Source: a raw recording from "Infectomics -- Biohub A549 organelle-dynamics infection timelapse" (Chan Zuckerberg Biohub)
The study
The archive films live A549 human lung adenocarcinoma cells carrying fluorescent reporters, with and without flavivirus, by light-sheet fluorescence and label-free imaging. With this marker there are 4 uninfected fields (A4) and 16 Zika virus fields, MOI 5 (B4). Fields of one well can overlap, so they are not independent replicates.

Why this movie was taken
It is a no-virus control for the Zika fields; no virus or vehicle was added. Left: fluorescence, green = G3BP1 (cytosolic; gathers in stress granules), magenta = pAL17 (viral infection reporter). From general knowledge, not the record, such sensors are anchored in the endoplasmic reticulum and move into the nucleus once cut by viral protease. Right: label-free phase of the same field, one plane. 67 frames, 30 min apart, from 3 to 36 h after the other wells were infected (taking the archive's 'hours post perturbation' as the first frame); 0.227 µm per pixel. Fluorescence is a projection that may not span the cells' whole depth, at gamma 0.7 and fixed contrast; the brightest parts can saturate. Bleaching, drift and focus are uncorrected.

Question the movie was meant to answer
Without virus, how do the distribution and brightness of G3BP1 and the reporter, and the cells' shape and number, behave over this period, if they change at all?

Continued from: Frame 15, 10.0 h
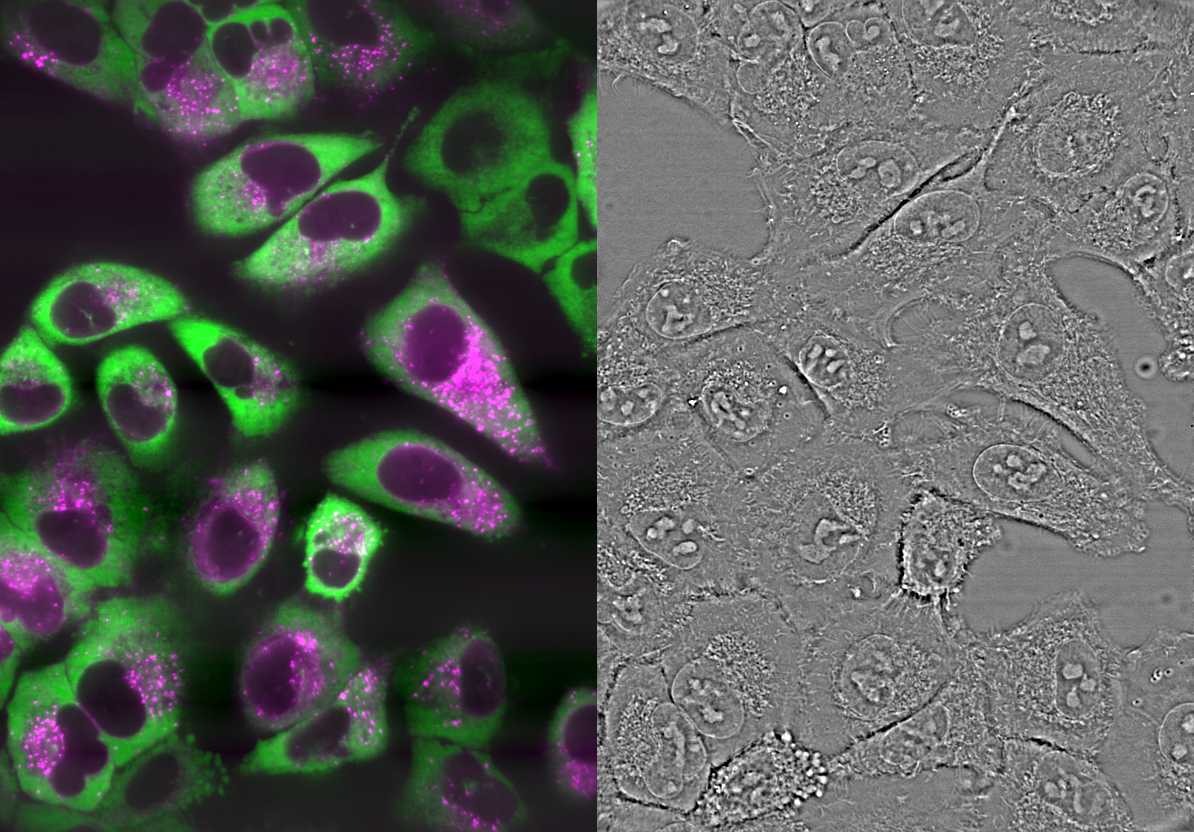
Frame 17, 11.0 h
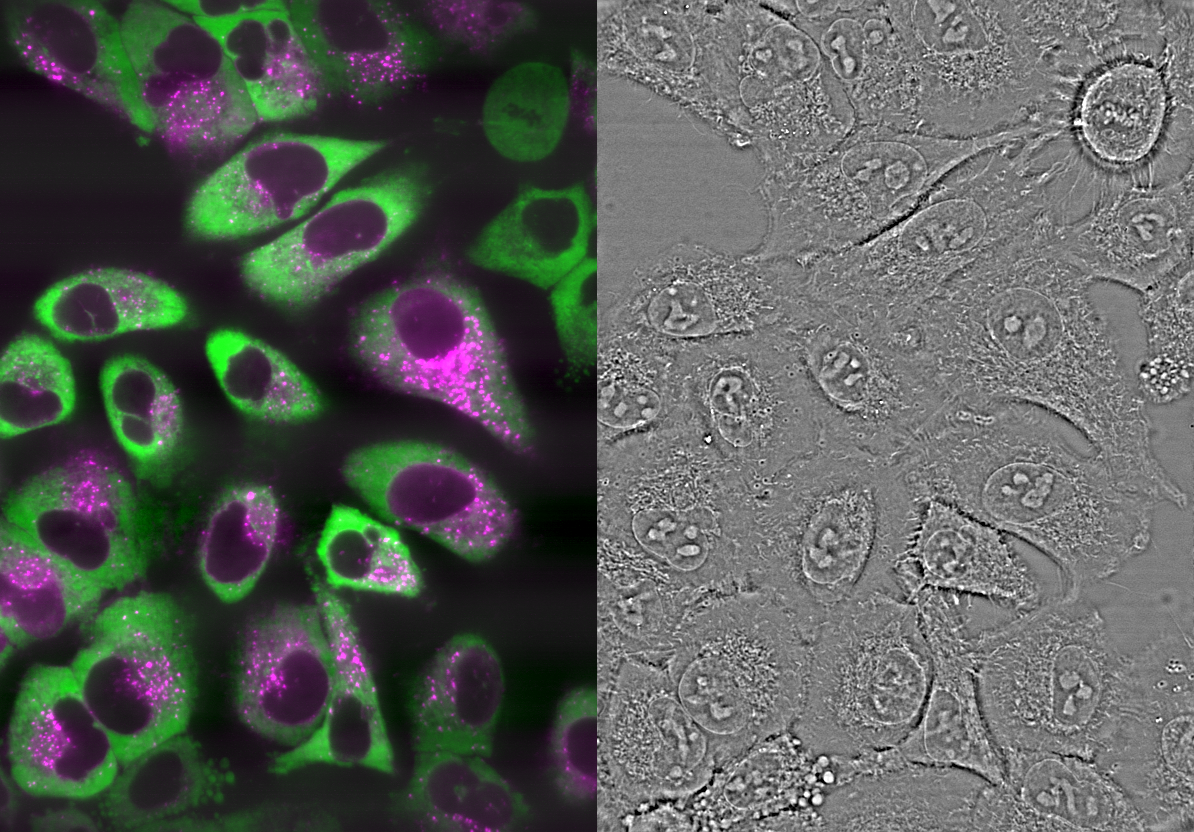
A fourth uninfected cell has entered mitosis: the dim, broad cell above the earlier right-hand daughters. At 10.5 h its nucleus still excluded G3BP1, though it looked coarsely granular in phase. By 11.0 h the cell has rounded up inside a halo of retraction fibres, with G3BP1 throughout except for an irregular central band, probably chromosomes congressing to a metaphase plate. That revives the prophase idea I weakened at 9.5 h, although a granular nucleus lasting over two hours more likely began as late G2. G3BP1 forms no granules as it rounds.

The narrow cell has respread again: its blebs shrank to a cluster on one flank by 10.5 h, then the body flattened around an intact main nucleus, with the reporter-rimmed bud or micronucleus still beside it. Repeated recovery favours alternating contraction and adhesion over apoptosis. Below it, a cell has pushed a slender process between neighbours, carrying reporter puncta. A small cell's nucleus is now deeply cleft by G3BP1-containing cytoplasm, probably a fold rather than division, since no mitotic rounding preceded it.

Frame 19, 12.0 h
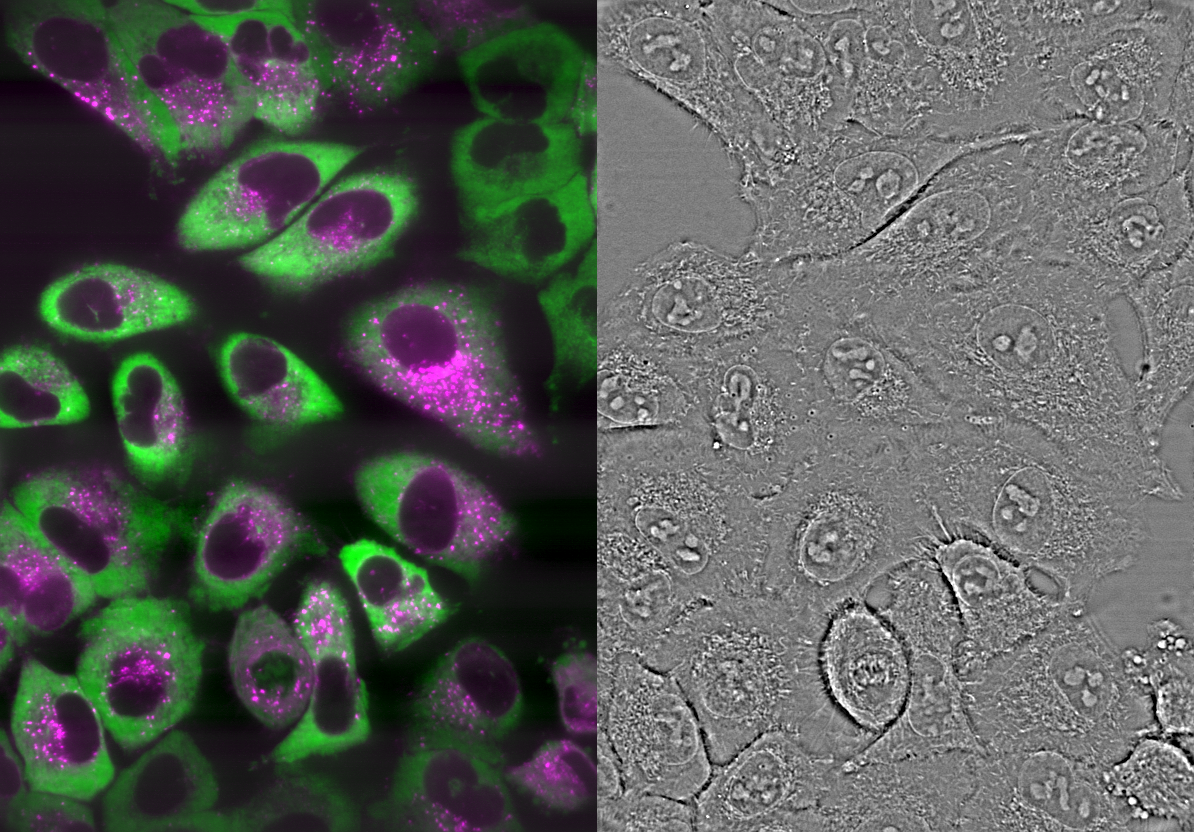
Cell proliferation continues at a steady pace. The fourth mitotic cell had split by 11.5 h, and by 12.0 h its daughters are flat around G3BP1-free nuclei. A fifth, at the lower right edge, went from a rounded metaphase cell to two blebbing, probably daughter, cells within 30 min.

A sixth is entering mitosis beside the cell with the slender process. At 11.5 h its intact nucleus was indented around clustered reporter puncta, probably membranes gathered at the centrosomes. By 12.0 h the cell has contracted, G3BP1 has partly entered the former nuclear region, and the puncta ring a largely reporter-free centre, consistent with envelope breakdown and spindle assembly excluding vesicles. The cell to its left, with puncta over a granular nucleus, may follow.

The cleft nucleus has reopened into a single peanut shape, confirming a reversible fold. The narrow cell remains spread, and the dim cell at the lower edge has lost its blebs. G3BP1 still forms no clear stress granules.

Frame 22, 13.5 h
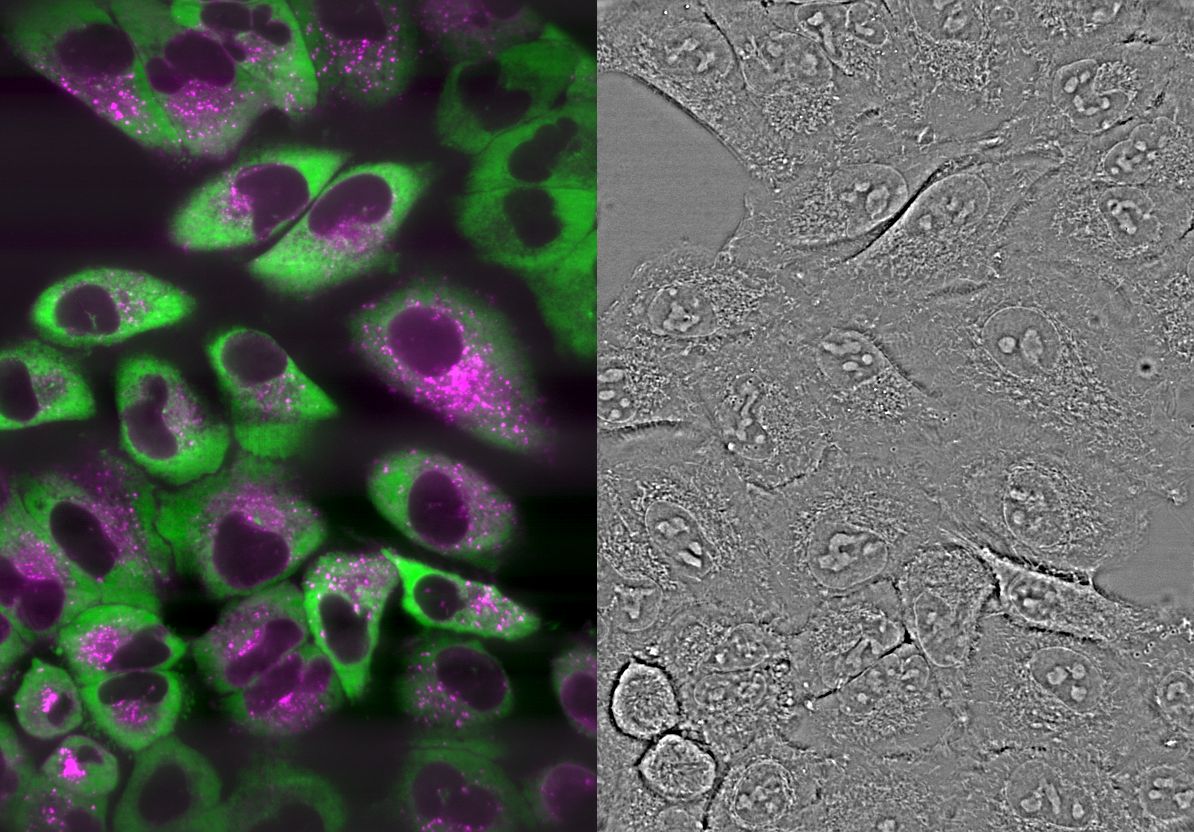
Three neighbouring cells divide in quick succession, so proliferation is accelerating locally. The sixth mitotic cell had split by 12.5 h. Its left neighbour did follow as I suggested: metaphase at 12.5 h, two cells at 13.0 h, and respreading around G3BP1-free nuclei by 13.5 h. An eighth, further left, rounded at 12.5 h, aligned a plate by 13.0 h and is now two rounded daughters. Shared ancestry might explain the clustering.

Reporter puncta disperse around the seventh cell's metaphase plate, then gather tightly beside the re-forming nuclei and later loosen, consistent with endosomes or Golgi membranes reclustering near the centrosomes. The sixth cell's daughters keep a faint nuclear reporter haze, which without virus is probably out-of-focus or unanchored sensor.

The fifth cell's daughters have flattened, the small peanut-nucleus cell has spread toward its neighbours, and the gap at the right has closed, so crowding is increasing. G3BP1 still forms no clear stress granules.

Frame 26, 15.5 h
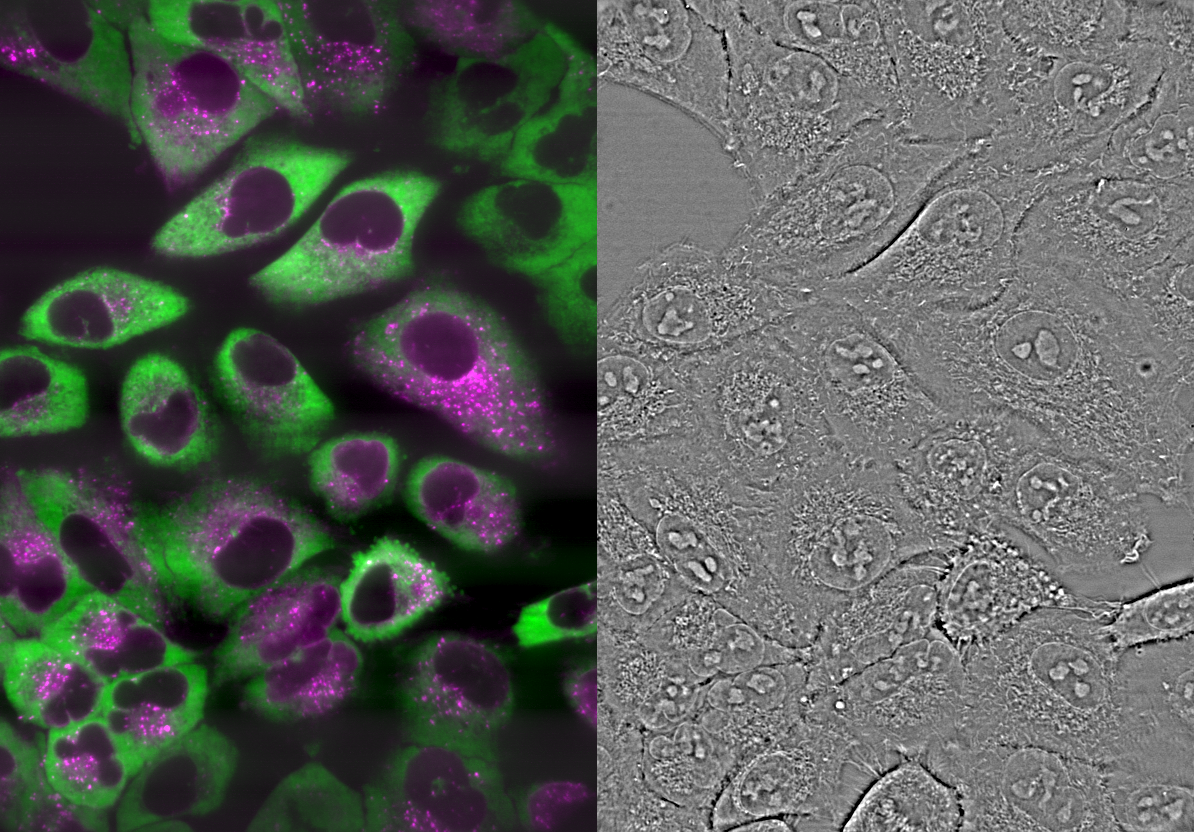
Proliferation continues without a stress response: a ninth cell, just above the two bright G3BP1 cells, divides on the same schedule as the others. Its nucleus was intact at 13.5 h. By 14.0 h the cell is angular rather than fully rounded, held by retraction fibres, and G3BP1 excludes two irregular patches about 10 µm apart, probably chromosomes in anaphase or not yet aligned. Two daughters are present by 14.5 h, and by 15.0 h their expanding nuclei wear a reporter rim, evidence that ER membrane has rebuilt the envelope; one is already notched around reporter-lined folds.

These nuclei carry more reporter haze than the mother's did, as in the sixth cell's daughters, so division does shift the nuclear baseline. G3BP1 over the same nuclei also roughly doubles although it is excluded from them, so the small, thick daughters probably add out-of-focus and envelope light; trapped soluble reporter may contribute. Either could mimic weak cleavage in Zika fields.

The eighth cell's daughters have flattened. A bright triangular cell withdraws its lower tip and by 15.5 h rounds up with G3BP1-filled blebs around an intact nucleus, while its bright neighbour migrates away. At the lower edge, a dim cell has rounded on retraction fibres, perhaps entering mitosis. The reporter-rich cell's juxtanuclear patch has dispersed again.

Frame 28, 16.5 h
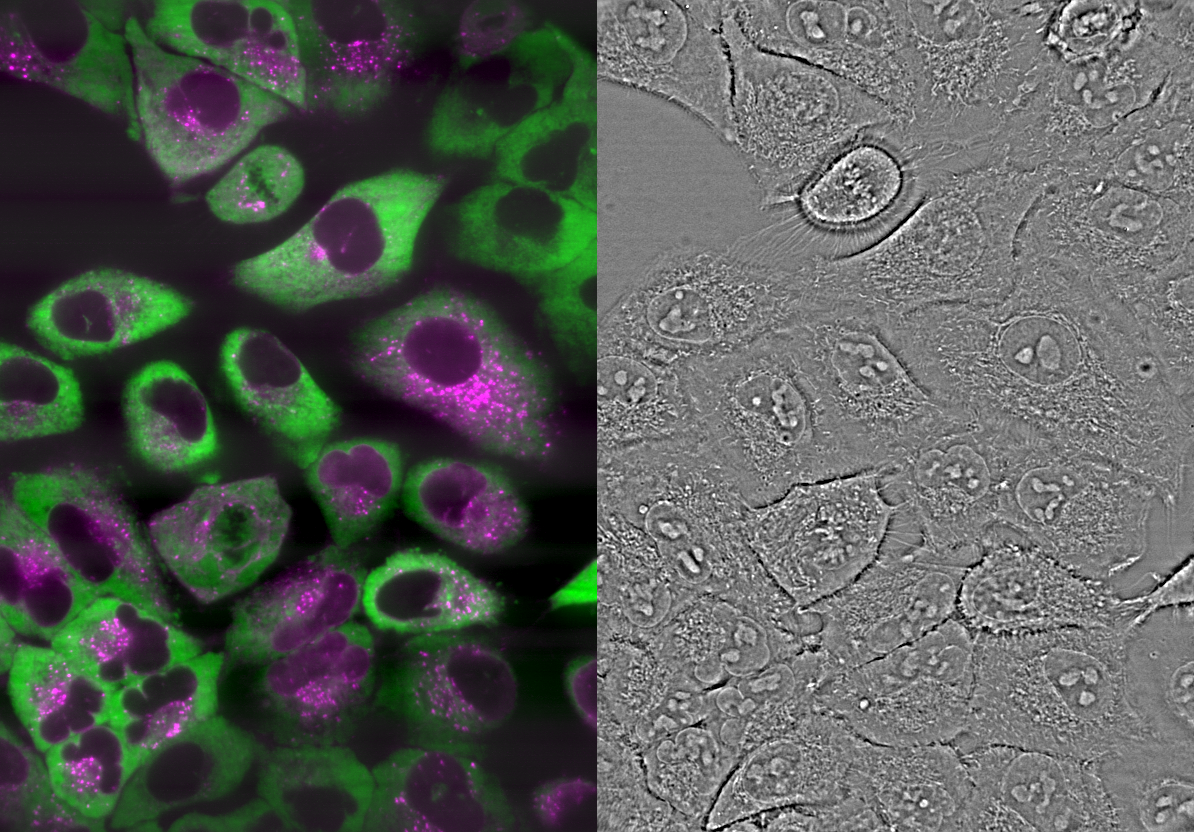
Two more cells enter mitosis almost together. At 16.0 h, the upper of the two bright G3BP1 cells had an intact nucleus indented beside clustered reporter puncta, probably at the centrosome. By 16.5 h it has rounded on retraction fibres around a narrow, G3BP1-excluding metaphase plate. The broad cell farther down has contracted into a polygon, and G3BP1 now patchily enters its former nucleus, consistent with envelope breakdown before plate formation. G3BP1 forms no stress granules in either cell. The other bright cell has a reporter patch beside its nucleus and may follow, but such patches also occur in interphase.

The blebbing triangular cell has lengthened and lost most blebs around an intact nucleus, so its rounding was reversible. The dim lower-edge cell had flattened by 16.0 h; whether it divided is unclear. A dim cell at the upper edge rounded by 16.0 h and is now small, with a compact, G3BP1-excluding ring like the re-forming nuclei of new daughters, so it has more likely just divided than begun to die; a sister would lie beyond the edge.

The clustered bright cells at lower left still have deeply lobed nuclei around reporter puncta, so nuclear smoothing is not uniformly quick here.

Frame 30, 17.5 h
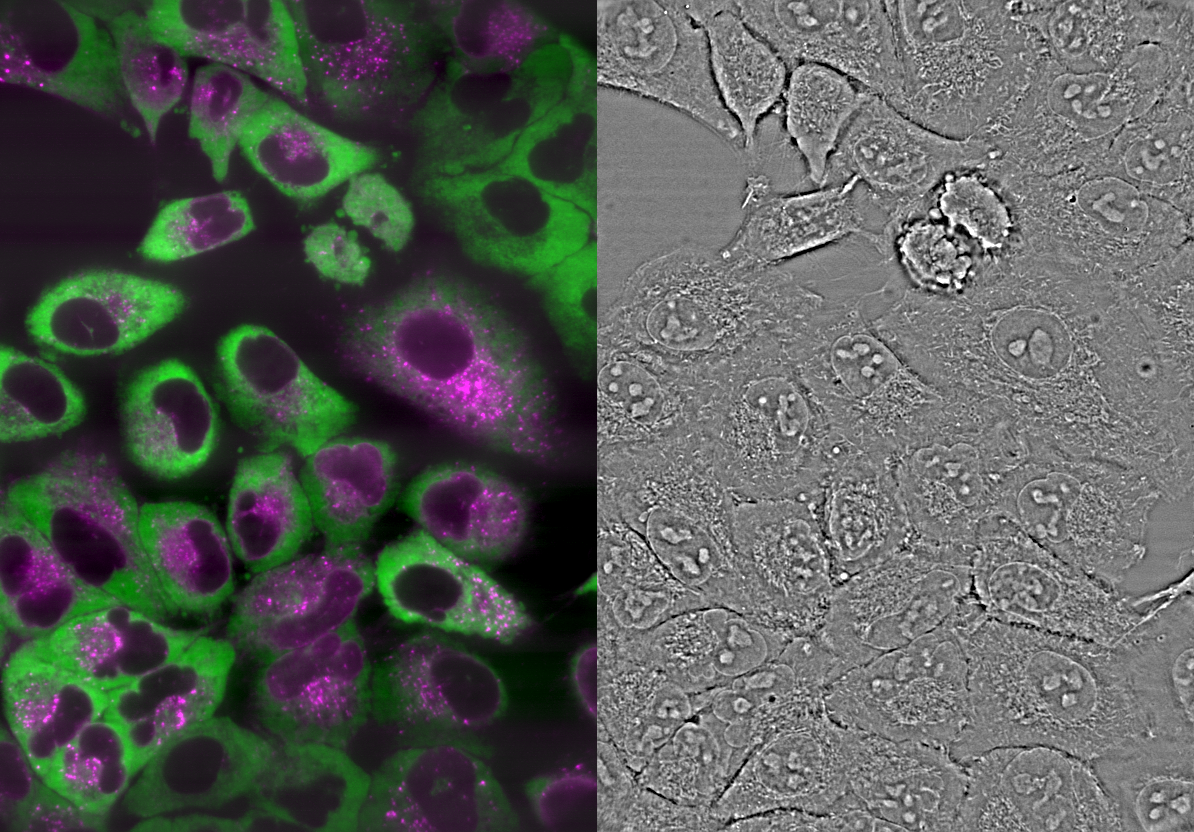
Four cells complete division within this hour, so the local burst of proliferation continues without stress granules. By 17.0 h the upper bright cell and the broad cell below had each become two daughters. By 17.5 h those daughters are spreading around growing G3BP1-free nuclei, with reporter puncta gathered in the nuclear concavities, probably as membranes recluster near the centrosomes. The broad cell split so soon that it was probably later in mitosis at 16.5 h than I judged.

The other bright cell did follow: it had a metaphase plate at 17.0 h and is now two blebbing daughters, each with a small central zone that still excludes G3BP1. The dimmer triangular cell above went from an intact nucleus to two tapered daughters within the hour.

G3BP1-filled beads left beyond one daughter's tip look like remnants of retracted membrane, not granules. The small cell at the upper edge flattened around a full-sized nucleus within 30 min, as fresh daughters do here, which rules out death and fits a division whose other daughter is out of view.

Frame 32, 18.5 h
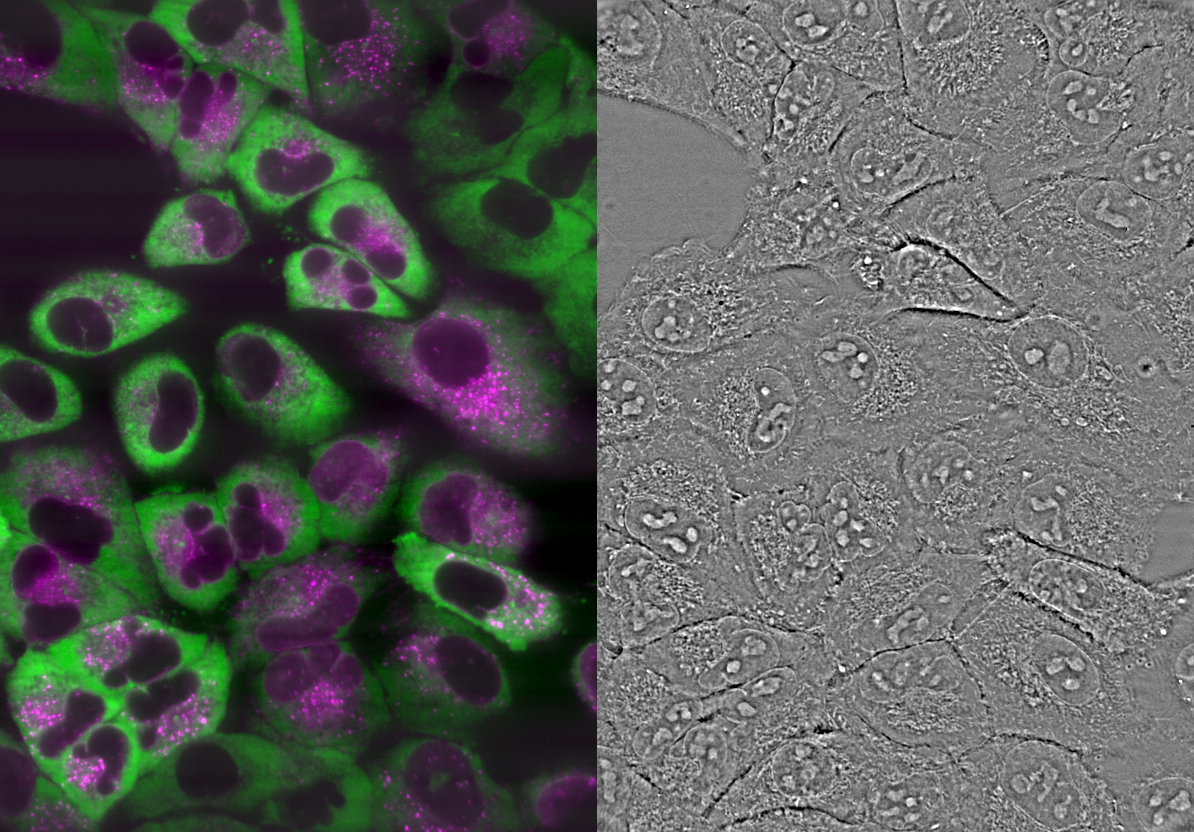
The daughter cells are rebuilding and flattening, and the burst of mitosis has paused, with no rounded cell left in phase. The two blebbing daughters had become smooth and tapered by 18.0 h, with G3BP1-free nuclei. By 18.5 h one shows two nuclear lobes flanking its reporter patch and the other three rounded ones. These may be lobes joined out of plane, or separate nuclei formed around missegregated chromosomes.

The triangular daughters also flatten around lobed nuclei, and a neighbouring pair below, probably the broad cell's daughters, deepen their clefts beside the reporter patches. Nuclei therefore do not simply smooth after division, as I suggested early on; some become more lobed, perhaps as they expand against centrosome-associated membranes and microtubules.

In the bright pair, nuclear reporter haze weakens as the cells flatten, and G3BP1 over the same nuclei falls with it, so part of the post-mitotic haze is probably out-of-focus light from thick cells. Other daughters retain theirs. G3BP1 still forms no clear stress granules.

